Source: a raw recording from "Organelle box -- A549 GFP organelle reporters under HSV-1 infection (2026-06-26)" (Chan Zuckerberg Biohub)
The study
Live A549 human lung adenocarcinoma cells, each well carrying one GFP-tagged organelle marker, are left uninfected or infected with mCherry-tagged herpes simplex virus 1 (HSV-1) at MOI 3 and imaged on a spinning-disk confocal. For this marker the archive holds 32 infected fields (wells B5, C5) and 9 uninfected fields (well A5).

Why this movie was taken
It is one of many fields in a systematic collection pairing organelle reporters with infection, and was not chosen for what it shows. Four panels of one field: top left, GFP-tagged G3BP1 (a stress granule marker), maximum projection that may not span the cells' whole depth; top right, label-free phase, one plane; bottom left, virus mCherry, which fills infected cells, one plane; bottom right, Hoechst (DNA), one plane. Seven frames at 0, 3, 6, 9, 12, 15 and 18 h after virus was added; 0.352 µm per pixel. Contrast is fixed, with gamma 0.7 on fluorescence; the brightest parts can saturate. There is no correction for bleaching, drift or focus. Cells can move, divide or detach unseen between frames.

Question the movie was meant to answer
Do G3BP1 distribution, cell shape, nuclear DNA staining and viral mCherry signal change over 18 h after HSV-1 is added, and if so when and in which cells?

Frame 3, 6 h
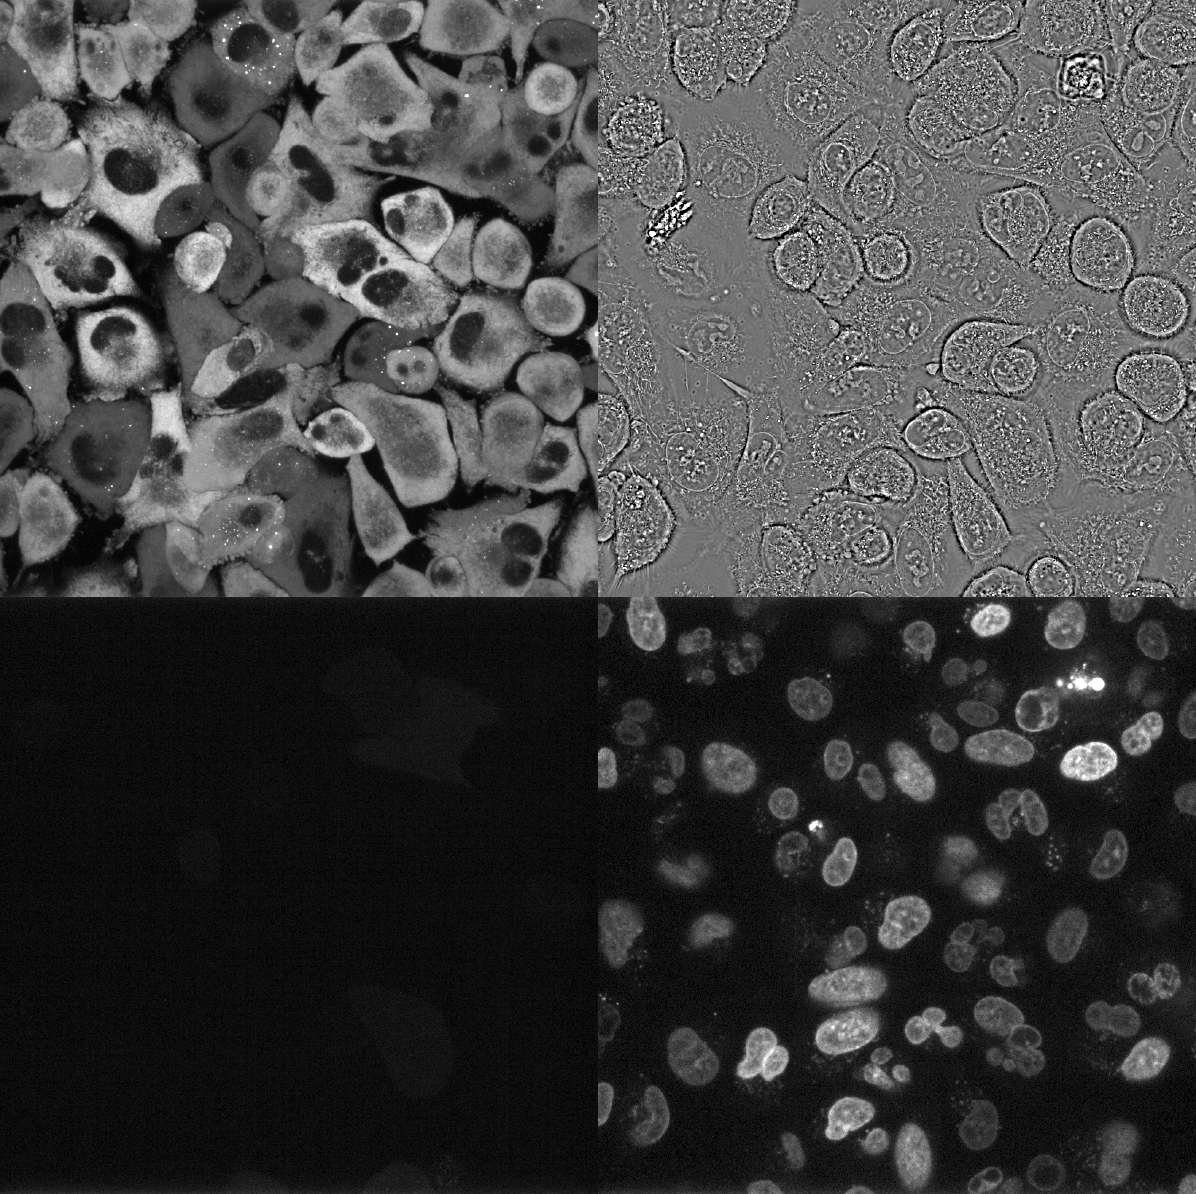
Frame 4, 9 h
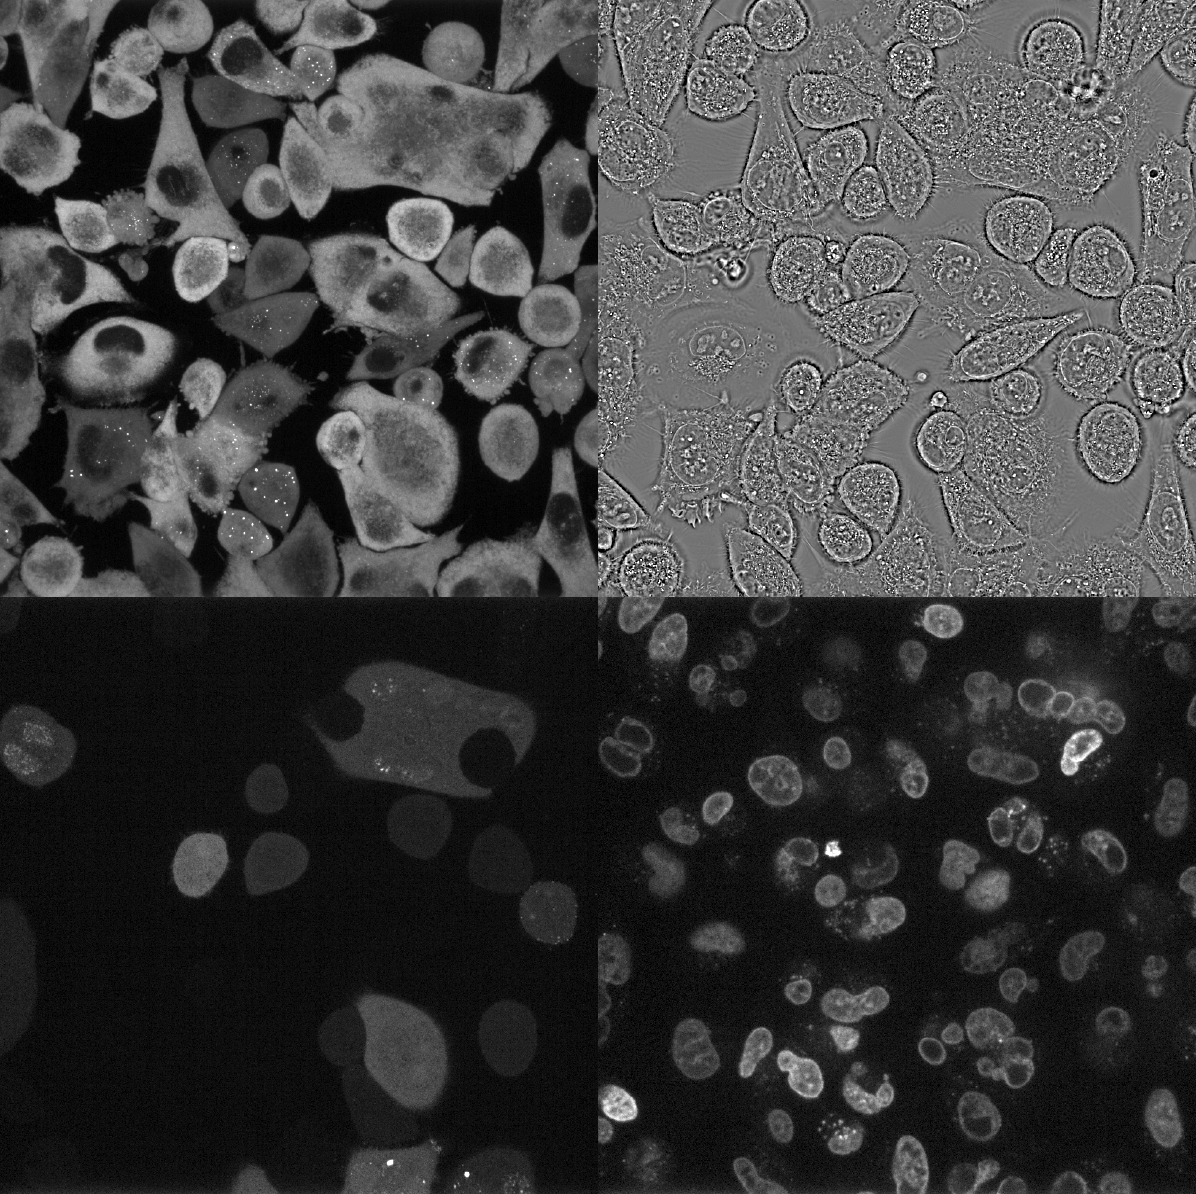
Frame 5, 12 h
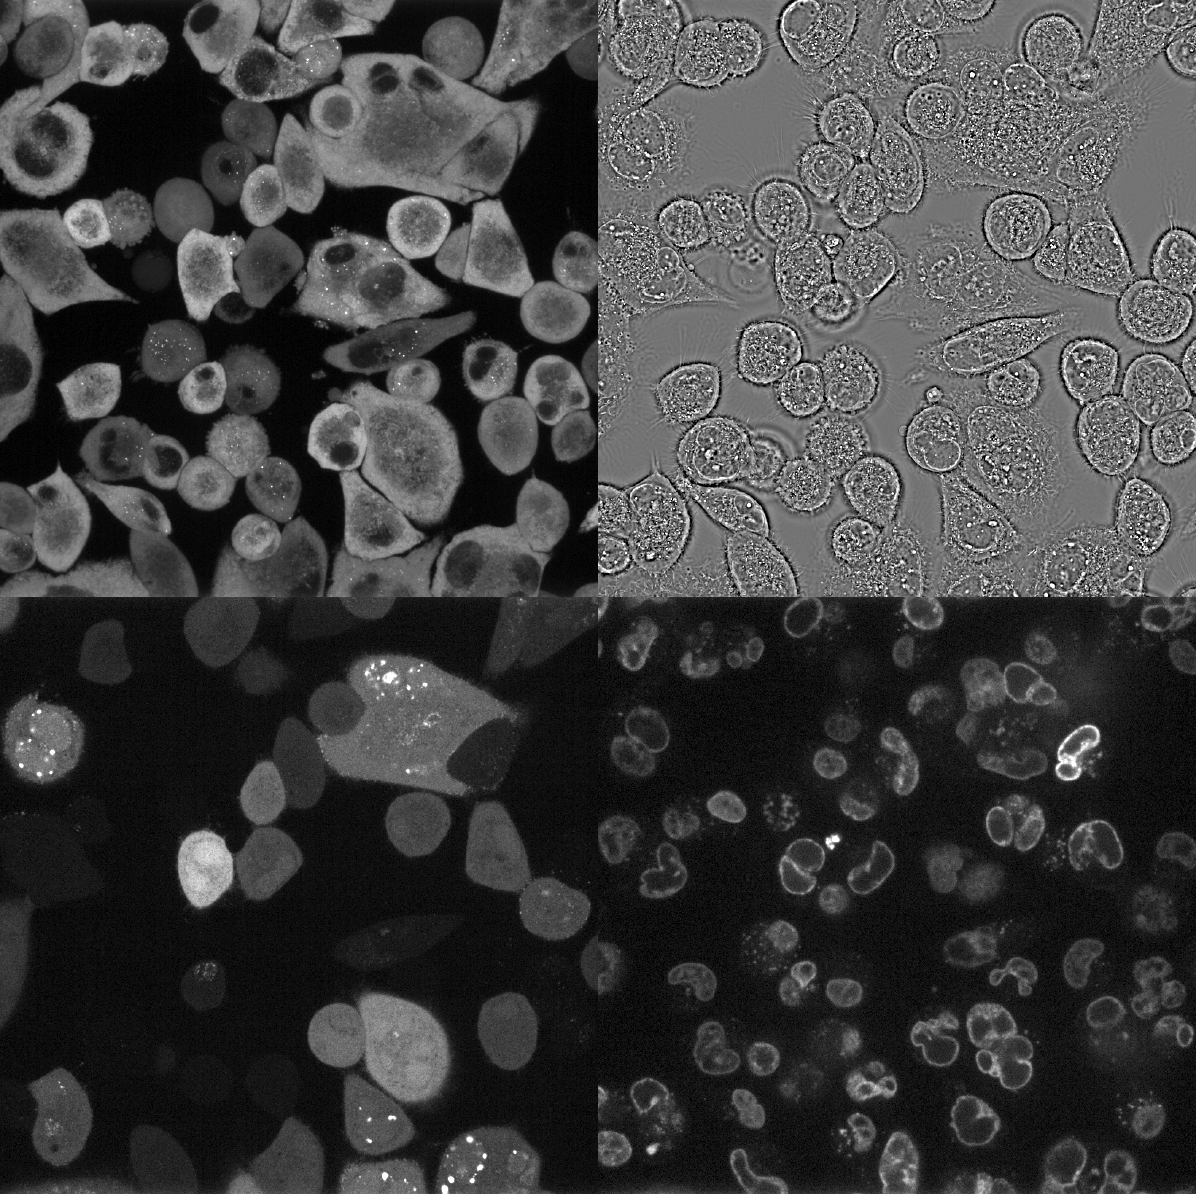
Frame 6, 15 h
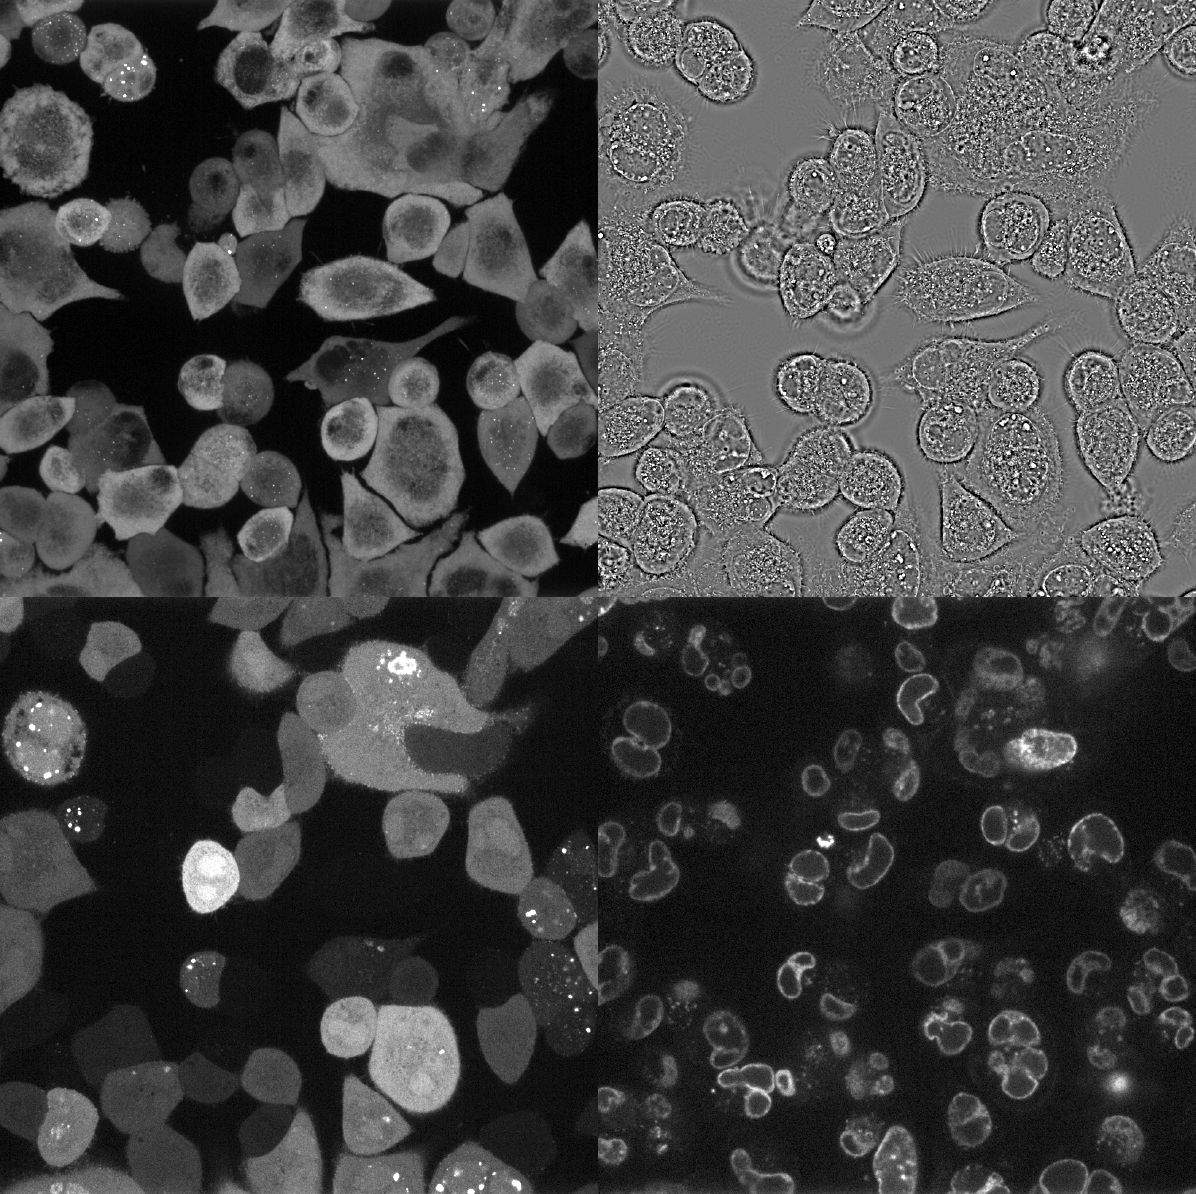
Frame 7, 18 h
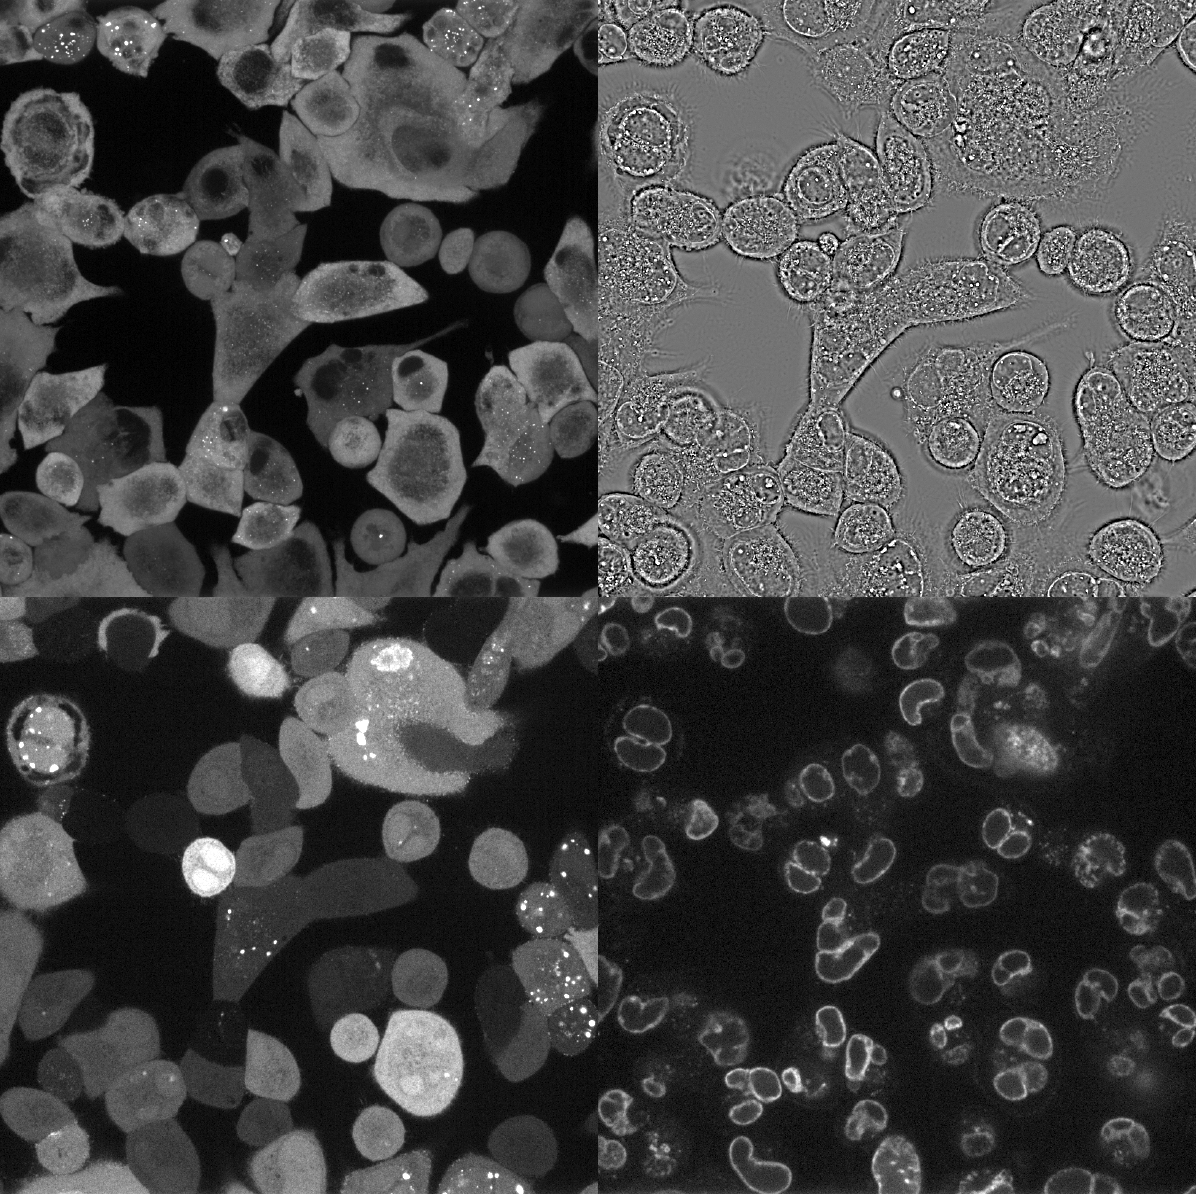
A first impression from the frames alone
G3BP1 puncta concentrate in cells with little mCherry, while the strongest expressers stay mostly smooth. Seen: from 6 h a minority of cells form puncta, mainly where mCherry is faint or absent, and most of the brightest mCherry cells remain smooth. Exceptions exist: one mCherry-positive smooth cell at 12 h was punctate at 15 h. Known: HSV-1 proteins can limit eIF2α phosphorylation and granule build-up. Inference: three orderings fit, namely virus suppressing granules, a granule-type response holding virus back, or puncta in uninfected bystanders. The cell-by-cell exceptions argue against a strict switch.

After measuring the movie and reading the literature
Granules appear mostly in cells lacking viral signal
In herpes-infected lung cells, small G3BP1 dots appear in a few cells, mostly cells with little of the virus's red signal; 8 of 12 dotted cells followed later turned red, so the dots are mainly not a mark of uninfected neighbours, but whether they slow the virus is untested.

The first reader's observation holds, with limits. The tests needed to name a cause (imaging every 10-15 min, an independent infection marker, PKR or RNase L knockouts) cannot be run on these movies.

Seen. From 6 h a minority of infected-well cells carry many compact G3BP1 dots. Multi-dot fragments are 134/2954 in four infected fields at 6-18 h, 13/1965 in two uninfected fields and 8/1865 in the same infected fields at 0-3 h. Poorer detection in brighter controls inflates the ratio.

Dots are scarce in the strongest expressers. At 9 h 4 of 46 punctate fragments lie in the top mCherry third, where 15 are expected (p=0.0005); at 12 h 4/29; the gap narrows to 12/53 at 18 h (p=0.049). It survives merging neighbouring fragments and restricting to fragments whose nuclei are in the imaged plane (3/27 at 9 h), the main check on comparing a projection with a single plane. Injected dots are recovered about as easily in bright-mCherry areas. One field, other2, does not show avoidance (2/5 at 9 h; reversed at 12 h).

The reader left three orderings open. Bystanders are not the main answer: 8 of 12 tracked punctate cells later turned red, 2 did not by 18 h and 2 were lost. By position, 21/25 low-mCherry punctate fragments exceed the cut-off by 18 h, against 172/184 without puncta. The tracks were unblinded and chosen as red-negative at 9 h.

A delay is suggested, not shown. From equal baselines at 9 h, punctate fragments are dimmer at 12 h (4.5 vs 7.7, p=0.002) and 15 h (10.3 vs 20.7, p=0.007), and equal at 18 h. A tighter baseline weakens this to p=0.04-0.05. Puncta at 6 h predict no significant lag; puncta at 12 h have not caught up by 18 h, on 8 fragments.

Untested. Whether virus clears granules, granules slow virus, or slow infection causes both. Dots fell in only 5 of 8 reddening cells, and one cell lost them without reddening, so fading with viral expression is not established. Stress granules and RNase L-dependent bodies, small G3BP1 foci known in A549, cannot be separated.

Known. HSV-1 antagonists of granule formation, G3BP1 puncta in some HSV-1-infected HT1080 cells (the nearest paper opened), and antiviral programmes in low-virus cells. What is left is the within-cell order, puncta before reporter, in A549 from 6 h. Two relevant papers could not be opened.

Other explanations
1. Granule-type response restrains the virus (about 20%, may overlap the main reading). For: lag from 9 h to 12 and 15 h; J and K stay punctate and negative for hours; 12 h lag not closed by 18 h. Against: 9 h lag closed by 18 h; none from 6 h; slow infection could cause both.
2. Uninfected bystanders as the main explanation (about 10%; possible for J and K). For: 2 of 12 tracked cells never turned red and 2 were lost. Against: 8 of 12 turned red; 21/25 by position. Late infection by spread from neighbours is not excluded, so puncta could still precede infection in some.
3. Cell distress or death (about 10%). For: G, J and L bleb. Against: many punctate cells are intact and later express mCherry.
4. Imaging artefact (about 5%). See projection check: in-plane restriction and injected-dot recall argue against.
5. Identity: small round dots fit RNase L-dependent bodies as well as stress granules; one marker cannot decide.

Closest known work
NEAREST OPENED: PMC13431489 (passages read): GFP-G3BP1 HT1080 cells with HSV-1 at MOI 1 form puncta in a fraction of cells, increased at 24 and 36 h, needing replicating virus and reduced by STING loss or PERK inhibition. Same: GFP-G3BP1, HSV-1, a fraction of cells. Left as new: A549, from 6 h, and each cell's puncta set against its viral reporter over time.
PMC4810271 (review, passages read): granule accumulation not observed with HSV-1 strains F and KOS; spontaneous granules late with vhs-defective strains; vhs, Us11, gB and ICP34.5 as antagonists. Differs: a minority of cells do form puncta here; the strain and genotype of this virus are not given.
PMC6570482 (passages read): antiviral programme confined to rare low-virus, abortively infected cells. Differs: transcripts, fibroblasts; most cells here go on to express.
PMC7008361 (passages read): RNase L-dependent small round G3BP1 foci in A549 after poly(I:C). Differs: no HSV.
PMC12011305 (passages read): HSV-1 activates PKR without ADAR1, including in A549; transient PKR activation also with ADAR1. No granule passages found.
Search openings only: PMC6821131, PMC13426940. PMC6052315 (Burgess and Mohr) and PMC3094992 could not be opened, so overlap is unchecked.

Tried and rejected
A loose dot detector (contrast 0.25) gave similar counts in controls and was dropped; raw dot density barely separates infected from control. Segmentation over-splits cells; merging nearby fragments kept the association. Title claim of the first draft, that granules often fade as mCherry rises, is withdrawn: fewer dots in only 5 of 8 reddening cells, and J lost its dots without reddening. M lost its dots before reddening. 6 h puncta do not predict a significant lag; the 12 h lag is reversed in the main field at 15 h (9.8 vs 7.7) and 18 h (48.7 vs 26.3) on 3 fragments. Several lag tests were run without correction; 0.04-0.05 values are weak. Only 4 of 32 infected and 2 of 9 uninfected fields examined.
PROJECTION AND DISPLAY: GFP is a maximum projection, mCherry one plane, so a cell above the plane could show dots with falsely low mCherry, and overlap could assign dots to the wrong cell. Restricting to fragments with in-plane Hoechst keeps the association (3/27 at 9 h), but this is only a proxy. Averaging does not create dots; saturation and gamma limit intensity comparisons; 3 h sampling can hide brief puncta.

